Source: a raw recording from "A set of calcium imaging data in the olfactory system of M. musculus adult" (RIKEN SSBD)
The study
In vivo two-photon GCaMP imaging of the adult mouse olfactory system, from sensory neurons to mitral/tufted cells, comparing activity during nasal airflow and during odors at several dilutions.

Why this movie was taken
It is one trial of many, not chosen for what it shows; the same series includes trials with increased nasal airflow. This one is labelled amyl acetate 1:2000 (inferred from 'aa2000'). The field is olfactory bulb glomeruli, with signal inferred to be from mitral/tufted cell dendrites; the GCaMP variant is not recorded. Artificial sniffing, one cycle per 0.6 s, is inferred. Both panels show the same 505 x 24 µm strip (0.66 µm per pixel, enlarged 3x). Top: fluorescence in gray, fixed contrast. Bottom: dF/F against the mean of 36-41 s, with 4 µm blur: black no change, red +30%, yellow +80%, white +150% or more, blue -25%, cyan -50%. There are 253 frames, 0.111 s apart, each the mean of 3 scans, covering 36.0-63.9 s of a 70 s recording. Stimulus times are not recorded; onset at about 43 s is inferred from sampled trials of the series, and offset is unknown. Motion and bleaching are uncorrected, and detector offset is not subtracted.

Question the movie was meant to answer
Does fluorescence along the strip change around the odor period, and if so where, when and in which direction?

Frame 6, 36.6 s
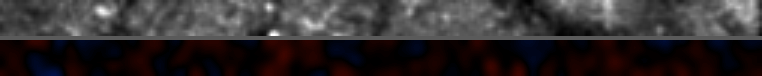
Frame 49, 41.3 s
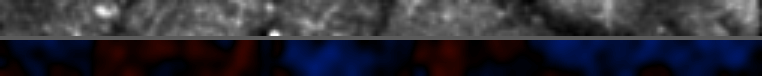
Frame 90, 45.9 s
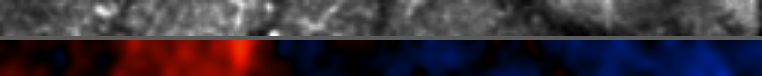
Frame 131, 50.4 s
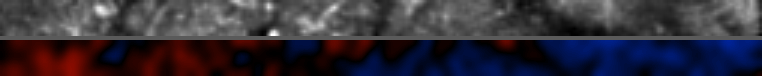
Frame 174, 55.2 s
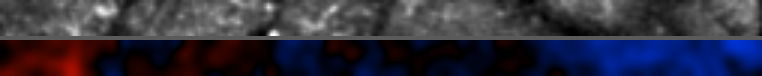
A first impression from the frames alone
One thin process outlasts its glomerulus by seconds. The surrounding neuropil has largely decayed by 45.5 s, but a narrow process stays strongly raised at 44.7, 45.5 and 45.9 s and merges with its surroundings only later. Neurites in one glomerulus are expected to share receptor input, so a longer response points to cell-specific physiology. It may be a different cell class, a sustained dendritic plateau, weaker inhibition or slower calcium clearance. Output from one glomerulus may thus carry both fast-adapting and persistent signals.

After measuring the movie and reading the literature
One thin process fires after its glomerulus
In one odor trial, 1 thin process among about 29 bright structures in the responding tissue brightened most distinctly about 0.8 seconds after its surroundings and stayed bright about 1.4 seconds longer, and it also brightened weakly at other times, so it seems to belong to a cell with its own timing.

What could not be tested comes first: there is one odor trial, no view of the soma, and no second movie that excites this glomerulus. Cause, cell class and mechanism are therefore inference.

When amyl acetate arrives, the left part of the strip brightens in one burst and fades to a small sniff-linked ripple within about a second. One thin process does something else. It stays about twice baseline until 45.5 s and falls below half of its early peak at 46.2 s, against 44.75 s for the tissue beside it. Of 30 responding bright spots, only the two on this process lag their flanks by more than 0.5 s; the other 28 lag by at most 0.22 s. The first reader's observation is correct, although the event ends near 46.5 s.

'Outlasts its glomerulus' is incomplete. The distinct signal reaches half height only 0.8-0.9 s after the glomerulus. In the first sniff the process rises about as much as its flanks, so an ordinary early response may be there too, hidden by out-of-focus light. The final decay is no slower than the neuropil's, which argues against slow clearance. Tissue shift, defocus and clipping do not explain it, nor does averaging or smoothing, which would affect all 30 spots alike.

The same line also lights weakly at other times. In the airflow movie there are five such events, a count that none of 62 other positions reaches. When events are chosen on the upper half of the line, the lower half brightens in 4 of 4 cases, and neuropil correlation after drift removal is -0.10. In the odor movie the case is weaker: three small events, a count that 3 of 62 positions reach, 2 of 3 confirmed by the other half, and a +0.37 correlation with neuropil. Independent activity is thus supported in one movie and unclear in the other.

The simplest account is one cell, probably mitral or tufted, with its own timing. Release from inhibition, a dendritic plateau, or a neurite of a cell driven elsewhere remain possible.

Diverse timing among cells sharing a glomerulus is established. The nearest paper I opened shows sister tufted cells differing in latency and duration under artificial inhalation (PMC6597857); another shows diverse sister mitral/tufted spiking (PMC5890244). What remains new is a single process, seen inside the glomerulus, with a late event of about two sniffs. The source paper could not be found, so I cannot say whether it shows this. I score it as a clear, modestly interesting case of known heterogeneity.

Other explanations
1. Slow calcium clearance or indicator saturation: about 5%. Against: flat or slightly rising top for about 0.8 s, no early excess, and decay tau 0.43 s vs 0.49 s for neuropil. Indicator saturation of a dim process is not directly tested.
2. Focus shift or motion exposing a static process: about 3%. Against: stable registration and image correlation, no other structure changes with it. No z-stack to test axial drift directly.
3. Neurite of a cell driven by another glomerulus, or a labelled juxtaglomerular cell: about 20%. For: weak events not shared with this glomerulus in the airflow movie. Against: +0.37 correlation with this glomerulus in the odor movie, and no positive correlation above 0.11 with three other areas.
4. Astrocyte or blood-borne cell: about 5%. Against: fast decay, fixed thin shape, inferred labelling.
5. Chance coincidence of a large spontaneous event with the odor: about 2-5%; only one trial.
MECHANISMS WITHIN THE BEST EXPLANATION, none tested: release from inhibition or rebound, an all-or-none dendritic plateau (flat top for it, smaller graded events against it), or late excitatory input.

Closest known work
Nearest: PMC6597857 (opened, passages). Two-photon GCaMP6f with artificial inhalation; sister tufted cell somata of one glomerulus differ in latency, time to peak and duration, and some mitral responses outlast sensory input. Same principle and similar preparation. What is left as new: a single process within the glomerulus whose distinct event begins after the first burst and spans about two sniffs, in one trial.
PMC5890244 (opened, passages): sister mitral/tufted cells of the M72 glomerulus show temporally diverse odor responses; unit recordings, not dendrites.
PMC3578271 (opened, passages): juxtaglomerular ON, OFF and inhibited cells; somata, and OFF cells follow odor offset.
PMC6397951 (opened, passages): juxtaglomerular cells of one glomerulus have confined onset latencies and correlated prestimulus activity, a contrast with this process.
PMC8059884 (opened, passages): glomerular glutamate and mitral/tufted calcium are closely matched; whole-glomerulus signals.
PMC4219419 (abstract only): heterogeneous mitral cell responses.

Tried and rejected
Motion, focus, clipping and display scaling as causes were tested and rejected. COULD PROCESSING MAKE IT? Three-scan averaging, gamma and light smoothing act equally on the 28 other spots, which show no lag, and cannot create a 1.4 s delay at one line; the line is visible in single gray frames without the dF/F blur. Clipping lowers early peaks but not the plateau. The excerpted strip and single plane do hide the rest of the cell. The template came from the odor event itself, so event maps chosen with it are partly circular; I therefore added a split test, choosing events on one half of the line and reading the other. A first fit that included the glomerular pattern cannot test the first sniff and was replaced by ridge-versus-flank rises. Sniff locking at 47-55 s: flanks 13.8 times background, raw process 5.1, process minus flanks 0.8, diagonal control minus flanks 2.3; no excess, which does not prove the process ignores sniffs. An injected quarter-amplitude template was recovered at 0.25. Possible suppression of the weak events during stimulation is too weak to claim.

